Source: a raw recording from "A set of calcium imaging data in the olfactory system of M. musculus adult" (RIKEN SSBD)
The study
In vivo two-photon GCaMP imaging of the adult mouse olfactory system, from sensory neuron cell bodies and their axon terminals to mitral/tufted cell dendrites and cell bodies. The collection compares activity during nasal airflow (natural breathing, artificial sniffing or continuous flow) and during odors at several dilutions.

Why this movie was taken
It is one of a series of short scans of the dorsal bulb in an anesthetized mouse, showing GCaMP3 in mitral/tufted cell dendrites in glomeruli. No odor is listed; the airflow condition and sniff times are unknown. Both panels show the same 509 x 56 µm strip, 0.66 µm per displayed pixel (enlarged 3x). Top: fluorescence in gray, lightly smoothed. Bottom: dF/F against the mean of the whole movie, 5 µm blur: black no change, red +12%, yellow +32%, white +60% or more, blue -10%, cyan -20%. Because the reference is the movie mean, blue means below average, not necessarily inhibition. There are 120 frames, 0.061 s apart, 0.0 to 7.3 s. Motion and bleaching are not corrected; detector offset is not subtracted.

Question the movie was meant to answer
Without a listed odor, does dendritic calcium change over these seconds, and if so where, when and with any regular rhythm?

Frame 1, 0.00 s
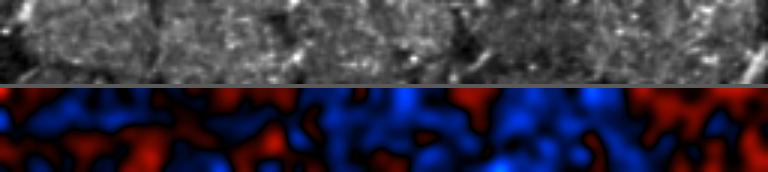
The mitral and tufted cells filmed here are the output neurons of the olfactory bulb. Each sends a primary dendrite into one glomerulus, where its tuft receives glutamate from sensory axons that share one odorant receptor, so each glomerulus is a separate input channel. Periglomerular and short-axon cells modulate this exchange, and sister tufts excite one another. When a tuft depolarizes, calcium enters through voltage-gated channels and glutamate receptors. GCaMP3 then brightens and fades over a few hundred milliseconds; in cortical dendrites its half-decay after a spike burst is about 190 ms [PMC3465963].

Other work shows that sensory neurons also respond to the mechanical force of airflow, and that breathing at 2-4 per second can drive the anesthetized bulb rhythmically without odor [PMC7378796]. This scan asks whether that happens with no odor listed; 16 frames per second is fast enough to follow a breathing rhythm.

The tufts form several rounded, finely textured neuropil territories with dim gaps between them, where a few bright oblique processes, probably dendrites, run. At this moment no glomerulus is firing as a unit. Calcium in the central territories and the next one along averages only 2-5% below its own movie mean, with patches near 10% below, while the first two and the outermost are near average. The low values could mean these tufts are between bouts of input, but one noisy frame cannot establish that.

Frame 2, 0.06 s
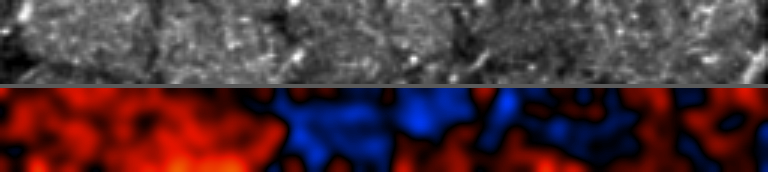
The mitral/tufted tufts in the first two glomeruli, at one end of the strip, appear to be starting a shared calcium rise. Within one 61 ms frame both go from near their averages to about 7% above as whole territories, with patches at 10-15% and more along the lower edge of the second. The rise stops near the dim gap before the central territories, which stay 2-4% below average. A border that matches the anatomy suggests separate channels receiving different input and argues against a uniform brightness fluctuation.

Probably sensory axons have begun releasing glutamate onto both sets of tufts, and sister-tuft excitation could help each glomerulus rise as a unit. Airflow could supply this drive, but its timing is unknown. A partial rise in one frame is possible for GCaMP3, but later frames must show that it persists.

The territory beyond the centre has drifted back toward average, which is within the flicker seen so far.

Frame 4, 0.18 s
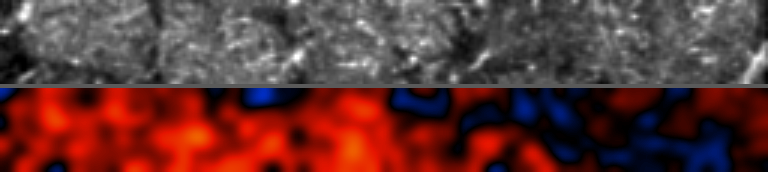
The mitral/tufted tufts of the first large central glomerulus have now joined the rise, one frame (about 60 ms) behind the first two. Their calcium climbs from about 4% below average through 3% above to 10% above, in two steps. The first two glomeruli peaked at about 11% at 0.12 s, one frame before the large central one, and are still 8-9% above. That persistence makes a real calcium rise more likely than a one-frame jolt, and the fine texture stays in place while it brightens, so sideways tissue movement is not the cause. A change in focus is harder to rule out.

The smaller central territory beside it gains less, about 3% above, and the tufts farther along remain patchy around average. The border I took as separating driven from undriven channels therefore reflected, at least partly, a difference in onset time. In other work, glomeruli with different receptors respond at different delays within one sniff. Later sensory input could explain this lag, but one rise cannot show a rhythm.

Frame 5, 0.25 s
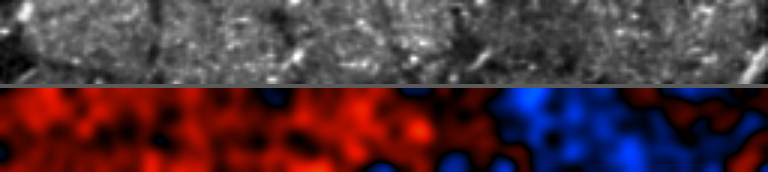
The tufts in the first two glomeruli and the large central one still hold raised calcium, at 5-7% above average, while those past the second dim gap begin to drop. The first of these far territories, and the tufts just beyond it, go from about 1% above to 4-5% below average; the outermost tufts barely change.

A fall of this size within 61 ms is fast but possible for GCaMP3 if calcium entry has stopped, so it does not require movement, and the bright spots in the dipping territory stay in place. Nor does it show inhibition. Periglomerular or short-axon cells, recruited by the active channels, might be suppressing these tufts, but a territory resting between bouts would also read below the movie mean. The active group is slipping too, so every territory may be past its peak. The contrast between the two groups supports separate input to different glomeruli.

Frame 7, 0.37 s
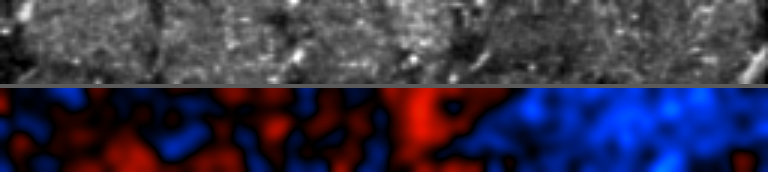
The mitral/tufted tufts in the first two glomeruli have lost their shared elevation: after declining over three frames from their peak, they were back near average by 0.31 s. The large central glomerulus reaches average one frame later, at 0.37 s, so the group that rose first also fell first. The smaller central territory is now the one clearly raised, about 6% above average and up to 12% in a band matching its own bright neuropil. Beyond the second dim gap, the dip has spread through the remaining territories and held for two frames at 5-12% below average, so it was not one noisy frame.

Staggered sensory input to separate channels, with lateral inhibition or simple rest in the far ones, could give this order. The decline over about 180 ms is within what GCaMP3 can follow when calcium entry stops, and borders that match single glomeruli fit input better than a tilt sweeping along the strip. A small focus change cannot be excluded. Whether the sequence repeats is still unknown.

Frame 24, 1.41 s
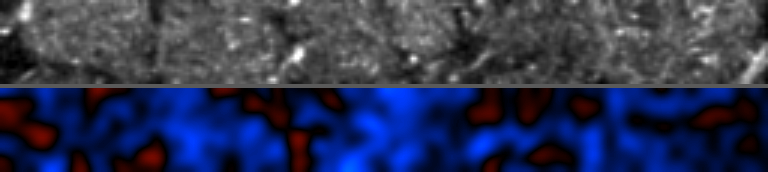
The mitral/tufted tufts have run through three more rounds of rise and fall, the first sign of a rhythm here. The first glomerulus peaks at 0.43, 0.80 and 1.17 s, one peak every 0.37 s, a plausible breathing rate under anesthesia. The large central glomerulus again peaks one frame later in the first two rounds, at 0.49 and 0.86 s, and stays raised longer in the third. Such a repeated order is what breath-driven input reaching different channels at different phases would give.

The rises respect the anatomy. At 0.43 s the first glomerulus is about 10% above average and its neighbour across the dim seam only 3%; at 0.80 s they are 7% and 3%. The far tufts cycle too, but around a lower level: they reach 4% above at 0.49 s, then only 3-4% below in the next two rounds, with a trough near 12% below at 0.98 s. By 1.41 s nearly all territories are 2-7% below average.

Whole territories swing by about 10% over a cycle, which GCaMP3 can follow. Tissue movement locked to breathing remains possible, but a shared shift would not obviously stop at the seam between two glomeruli. No glomerulus has gained lasting calcium.

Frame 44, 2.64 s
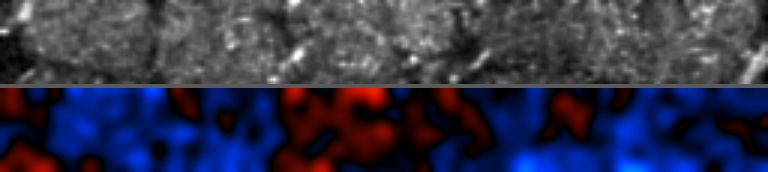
The mitral/tufted tufts keep cycling, and no glomerulus has gained lasting calcium. Most territories peak together at 1.53, 1.78-1.84, 2.21 and 2.52-2.58 s, so the cycle is about 0.34 s, or close to three per second, plausible for breathing under anesthesia.

The large central glomerulus does not respond equally to every round. It reaches 7% above average at 1.84 s while its small neighbour sits 4% below across a sharp border, barely rises at 2.21 s when the first two and far tufts do, and is back to 4% above at 2.58 s. Such waxing and waning in one channel fits variable input or local inhibition, and is hard to get from a shift of the whole tissue.

The territories sink at 2.33-2.39 s by 4-8%, except the small central one, which falls only 1-2%. Most are back 2-3% above average by 2.52 s. The first two fade first, and by 2.64 s mainly the large central glomerulus remains above average, so its late hold recurs. The tufts past the second gap rise with the others, which weakens my suggestion that active channels suppress them.

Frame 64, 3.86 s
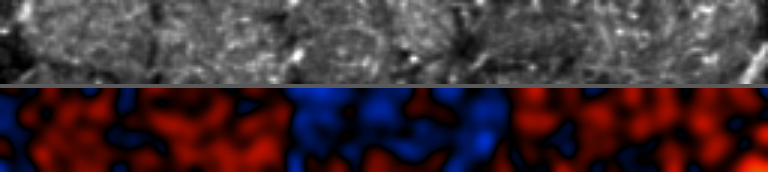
The mitral/tufted tufts repeat the cycle of roughly one third of a second, with no glomerulus gaining lasting calcium, but the pattern of active territories changes from round to round. At 2.88 s the first two glomeruli and especially the small central one are raised, the latter by 5%, while the far tufts stay 6-8% below. At 3.13 s the far tufts lead instead, 4-6% above average, while the large central glomerulus is 7% below. A deep trough follows at 3.37 s, down to 13% below in the far tufts.

The first two glomeruli rise from 3.50 s, and by 3.56 s the second is 9% above, with patches near 20%. The large central one peaks a frame later, at 3.62 s, about 7% above, climbing 8 points in the first 61 ms. Most tufts are low again at 3.74-3.80 s, and by 3.86 s the first two and far territories rise before the centre.

The small central territory stays 3-4% below average while its large neighbour peaks, although it led at 2.88 s. Changing combinations of territories with anatomical edges fit separately driven channels better than one repeated tissue movement, which should raise and lower the same places each time. Neuropil at different depths responding differently to focus is not excluded.

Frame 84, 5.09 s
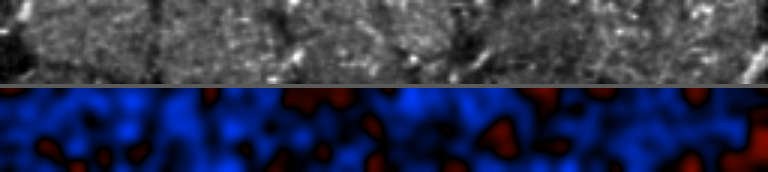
The mitral/tufted tufts are at a trough of the rhythm at 5.09 s, about one third of a second after the one at 4.78 s, and no lasting calcium change has built up. The strongest event since 3.86 s is a joint rise of the two central glomeruli at 4.23-4.36 s: the large one reaches 10% above average and the small one 7%, while the first glomerulus stays near or below average and the far tufts gain at most 5%. The rise stops at the gaps on either side. One round later, at 4.54 s, the first two glomeruli and the small central one are raised, but the large one is not.

All territories are low at 4.78 s, by 4-10%. Nearly the whole strip recovers by 4.97 s, the far tufts from about 10% below to 3-7% above in 0.18 s. The large central glomerulus holds slightly raised to 5.03 s, after the first two fade, while its small neighbour is 4% below.

The two central glomeruli can therefore rise together, separately or in opposite directions, as channels with their own input strength and timing could. The tissue stays in register within a fraction of a micrometre, which argues against sideways movement; a focus change cannot be excluded. Without sniff timing, the rhythm cannot be tied to airflow.

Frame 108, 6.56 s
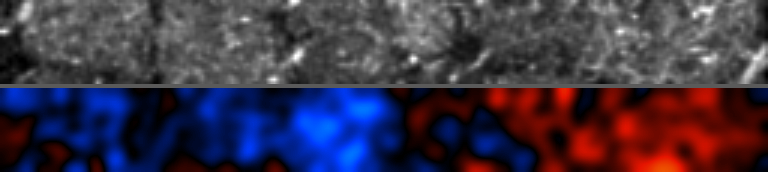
The mitral/tufted tufts past the second dim gap have moved to a higher level, the first offset between territories that outlasts a cycle. It builds over several rounds. Their peaks reach 9-13% above average at 5.34 s and 10-14% at 5.95 s, and by 5.77 s even the trough is 1-4% above; at 6.13 and 6.44 s troughs lie near average instead of the 5-10% below seen before. At 6.56 s they are 3-6% above. All the far tufts change together, as if they share one drive.

The large central glomerulus fires its own strong burst at 5.95-6.01 s, 10-11% above average within sharp borders. At 6.01 s the first two glomeruli are near average and the small central one is 4% below. It then sinks to 10% below by 6.56 s. The first two keep their brief rises, the latest at 6.26-6.32 s, and fall to 6-8% below at 6.44-6.50 s.

The far climb is slow enough for GCaMP3 and could reflect stronger or less completely cleared input to those channels, or changing neuromodulation. Bleaching would not brighten them. A slow focus change is possible, but the fine texture stays in place, and the first two glomeruli showed no matching steady decline while the far end climbed.

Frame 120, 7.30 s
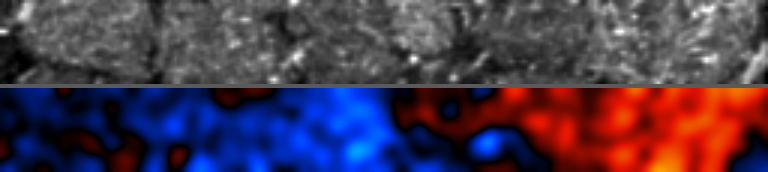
The tufts at the far end keep their higher level through two more cycles' worth of time, so the offset is sustained. The outermost territories stay 5-13% above average throughout and end at 10-13%, with patches near 20%. Their rhythm has shrunk from swings of 10% or more to a few percent, as if calcium no longer cleared fully between rounds, though that is a guess. The nearer part of the far group fades back to 0-4%.

The large central glomerulus recovers sharply, from 10% below average to 9% above at 6.69 s, then declines to 11% below at 7.30 s. Its small neighbour rises with it to 8%, but stays 4-7% above until 7.12 s, so a sharp border appears between them as the large one falls. The first two glomeruli keep the fast rhythm: low at 6.87 s, slightly raised at 6.99-7.05 s and 7-9% below at 7.24 s.

Anatomical borders, different timing in neighbouring territories and a texture that brightens without shifting favour separately driven calcium over tissue movement, although a focus change along the depth axis was not measured.

Overall, the tufts show a rhythm of about 0.34 s throughout and a late rise at one end. Calcium is the likelier source; whether airflow drives it needs sniff timing.

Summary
Each glomerulus is one olfactory channel: sensory axons sharing one receptor excite the tufts of their mitral and tufted cells, and calcium entering the tufts brightens GCaMP3 in that territory. In this strip, tuft fluorescence cycled about every 0.34 s (2.9 per second), some 21 times. Whole territories typically swung by about 10% of the movie mean; since detector offset is not subtracted, the true swings are larger. Most territories rose nearly together. The large central glomerulus lagged by about 50 ms on average, and the small central one followed the rhythm only weakly.

The size of each territory's response varied between cycles. The first glomerulus rose largely alone at 0.43 s, both central ones rose at 4.29 s, and the large central one rose between quiet neighbours at 6.01 s. The far tufts averaged 2-7% below their mean until about 4.5 s, then climbed from about 5.3 s with increasingly high peaks and troughs, ending 10-13% up in the outermost territories. The large central glomerulus burst to 9% above at 6.69 s before falling to 11% below by 7.30 s.

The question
Largely answered for whether, where and when; not for the cause. With no odor listed, tuft fluorescence changes in every territory, with a regular rhythm of 2.9 per second, plus irregular bursts in single glomeruli and a slow rise at the far end.

Calcium is the likelier source. The changes stop at the gaps between glomeruli, and neighbours differ in timing and size. The tissue stays in register to about 0.1 µm, and fine texture brightens in proportion to its territory. In the first two and large central glomeruli the rise is somewhat faster than the fall, as an indicator would give. Two other scans of the series show a 2.7-2.8 per second rhythm in some territories beside others that hardly cycle. GCaMP3 half-decay is about 190 ms in cortical dendrites [PMC3465963], so it can carry partial swings at this rate, though the steepest falls are near its limit. Movement along the depth axis was not measured and may contribute.

Anesthetized rodents breathe 2-4 times per second, and bulb neurons lock to breathing without odor [PMC7378796]. The rhythm fits this, but airflow condition and sniff times are unknown, so it cannot be assigned to airflow.

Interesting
1. The large central glomerulus lags the first by 52-57 ms in each quarter of the movie. Different receptor inputs could have different breathing phases. Confidence is high in the lag, moderate in a neural cause. Align cycles to recorded respiration, then block nasal airflow while the animal breathes through a tracheal tube.

2. The two central glomeruli change independently across a sharp border: the small one is low while its neighbour is raised at 1.84, 3.56-3.68 and 6.01 s, both rise at 4.29 and 6.69 s, and the small one outlasts its neighbour at 6.87-7.12 s. Separate input or lateral inhibition could do this. Confidence in a neural cause is moderate. Image several planes with a calcium-insensitive red marker, then block glutamate or GABA receptors locally.

3. The far tufts climb over about two seconds while their fast swing shrinks at the end. Calcium that no longer clears between cycles, or changing neuromodulation, could do this; slow focus drift is the main alternative. The bright process at that edge does not change steadily, and the first two glomeruli show no matching steady fall, which weakens a tilt. Confidence in real calcium is moderate to low. Repeat with focus tracking and longer recordings.

